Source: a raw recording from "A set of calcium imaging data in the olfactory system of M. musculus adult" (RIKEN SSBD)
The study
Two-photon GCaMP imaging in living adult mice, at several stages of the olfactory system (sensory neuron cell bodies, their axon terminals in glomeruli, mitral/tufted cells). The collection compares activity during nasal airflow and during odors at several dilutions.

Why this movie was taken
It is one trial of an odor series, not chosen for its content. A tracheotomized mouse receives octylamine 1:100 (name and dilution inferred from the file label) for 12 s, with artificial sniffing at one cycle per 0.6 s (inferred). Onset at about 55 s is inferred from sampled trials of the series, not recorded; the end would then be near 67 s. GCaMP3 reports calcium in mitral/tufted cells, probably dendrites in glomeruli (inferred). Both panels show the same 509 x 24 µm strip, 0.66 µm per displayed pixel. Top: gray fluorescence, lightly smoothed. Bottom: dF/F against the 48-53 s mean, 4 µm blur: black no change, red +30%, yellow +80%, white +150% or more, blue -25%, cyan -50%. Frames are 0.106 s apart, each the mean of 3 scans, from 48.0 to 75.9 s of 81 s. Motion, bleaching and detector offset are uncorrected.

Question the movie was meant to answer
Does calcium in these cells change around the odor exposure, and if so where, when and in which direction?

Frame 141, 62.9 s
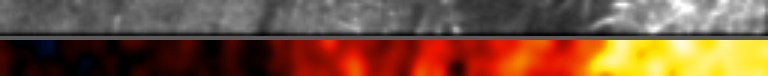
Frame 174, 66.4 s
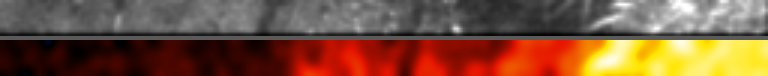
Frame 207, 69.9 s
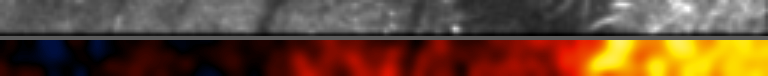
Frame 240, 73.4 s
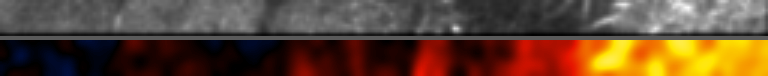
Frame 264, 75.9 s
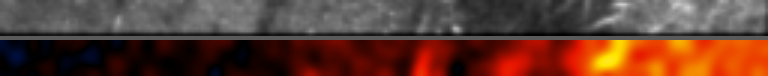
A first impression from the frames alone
One glomerular region stays strongly active about 9 s after the inferred odor end while its neighbour on the other side returns almost to rest. Seen: the late group holds about 100-130% until about 67.4 s and is still about 40-57% at 75.9 s, with some processes near 80%. The third group falls from 20-35% to about 7% by 73.4 s. Known: GCaMP3 decays in about a second or less, so indicator decay cannot account for many seconds. Inference: a high-affinity receptor still sensing residual amine in the mucus, or self-sustaining excitation within the glomerulus (dendritic glutamate spillover, external tufted cells). Octylamine is a sticky base, so slow clearance is plausible. The notes report the same slow recovery in three sister trials.

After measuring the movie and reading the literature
Smell response lingers after sniff timing resets
In four of four recordings from one mouse and one imaging strip, after an amine smell probably stopped, one bright patch of the olfactory bulb lost about a quarter of its signal within a second and its sniff-locked ripple returned to clean-air timing, yet about half of its signal remained 7-9 seconds later.

What cannot be tested comes first: no odor sensor or valve trace, no trial without octylamine, one strip and probably one animal, and nothing after 75.9 s. The cause is therefore open.

A mouse breathing through its windpipe has air drawn through its nose on a fixed rhythm, and octylamine is added for 12 s. Some dendrites in the strip respond at once; those at the right end join 4-6 s later and become the brightest. The first reader noticed that they stay bright after the odor should have ended while another late group fades. This is so in 4 of 4 trials: at the end the late region is at 0.47-0.58 and the third group at 0.06-0.09. Gray intensity agrees, the quiet side is flat and the late region scarcely moves.

Two corrections matter. The late region does not simply hold: it loses 20-26% across 67.35 s in 4 of 4, more than at any later time. This fits odor end near 67.3 s and shows that the indicator can fall fast in these pixels, so the tail implies lasting calcium entry (inference). And lasting signal is not special to it: it keeps 47-59% of its level before offset, the third group 25-41%, but the early groups 68-99%.

The sniff rhythm adds a clue. The late region ripples with airflow before odor. From about 62 s, not from odor onset, its ripple shifts by 28-49 degrees in 4 of 4, and by about 67-69 s it is back, while mean calcium is still about three quarters of its odor level. The test does not depend on the assumed sniff frequency. Blocks within trials give p = 0.00005 but are not fully independent; four trials alone give p = 0.125. The third group does the reverse: a ripple nearly absent before odor is larger after it than during it, as its mean falls (4 of 4).

I favour amine retained in the nose (about 45%), then a circuit afterimage (about 33%), then weak odor still in the air (about 15%). Slow rise and fall together favour the first; rebound of the early groups favours the second; the third group's ripple allows the third. The phase return does not separate the first two.

Lasting post-odor activity is known; the nearest paper opened is PMC13066794. Odor-induced phase shift is attributed to the likely source paper, which I could not read. What may be new is the separation of sniff phase from mean level at odor end, in these four trials. Deciding tests: an odor sensor, stopping airflow at offset, and imaging sensory axons in the same glomerulus.

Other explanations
1. Local or network persistence (odor afterimage, recurrent dendritic excitation, feedback), about 33%. For: post-odor glomerular patterns lasting many seconds are in print (PMC13066794); phase resets while the mean stays high; early groups rebound. Against: that paper stresses OFF patterns inverted from ON; here sign and map are kept.
2. Weaker odor still arriving in the air, about 15%. For: sticky base; third group stays sniff-locked in 4 of 4. Against: fast fall and phase return in the late region, 4 of 4. But no phase shift is seen in the first 5-6 s of odor either, so an unshifted phase does not prove that inhaled odor is absent.
3. Slow indicator decay, under 3%. The same pixels lose 20-26% in about a second, then fall much more slowly.
4. Bleaching, drift or focus, under 3%. Quiet side flat, shifts small, map kept; slow axial motion was not measured directly.
5. Blood-flow or glial signal, under 3%. Not tested; bright processes stay in place.

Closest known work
Nearest opened: PMC13066794 (passages): mitral/tufted glomerular imaging in awake mice, 5 s odors, odor-specific activity for seconds after offset and up to the whole interval. Same: lasting post-odor glomerular signal. Differs: inverted OFF patterns, other odors, no fixed sniff clock. Left as new against it: same-sign tail with sniff phase back at its clean-air value.
Iwata et al. 2017 (not opened; described in PMC12506969, passages opened): sniff-driven ripple and odor-induced phase shift. The shift itself is therefore known; the return after odor is unknown to me.
Patterson, Lagier and Carleton 2013, PMC3761593 (not in the collection): by its title, odor representations persist as an afterimage.
PMC6056506 (passages): very sensitive amine receptors with dorsal glomeruli; no offset kinetics in the passages read.
PMC9352350 (passages): amine glomeruli in sensory input; no offset tail in the passages read.
PMC3578271 (passages): OFF responses in juxtaglomerular cells, described as transient.
PMC6826284, PMC5719977, PMC4585128 (no match to the words searched): nothing on an offset tail in what was read.

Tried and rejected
Colour-scale artefact: both panels agree for level and phase. Averaging: three-scan frames at 0.106 s sample a 0.6 s cycle about 5.7 times and treat every epoch alike, so they cannot create an epoch-specific shift; fine timing within a sniff is lost. The 4 um blur could mix neighbours at the region's edge, but the shift is also found in quarters far from it. Detector offset changes dF/F size, not timing. The excerpt hides the end of the tail. dF/F is clipped at 150%, but region means lie below that.
Against my earlier reading: fitted fade constants (13-22 s) hit the offset bound and are not reliable. My block test of clock frequency showed that the baseline-to-odor shift depends on the assumed frequency, reversing in one trial at one extreme; the frequency-free test replaced it. The edge ripple after odor is at noise in trial 16, so phase is not claimed there. Third-group ripple in odor in trial 20 is small (0.009 against noise 0.003). Registration of the left part shows up to 0.4 pixel shift.
Carry-over: late/quiet resting brightness rises 0.90 to 0.96 over files 16 to 20, but so does overall brightness; undecided. Late onset slows with file number (59.5, 60.4, 60.7, 61.4 s); file order as trial order is inferred.

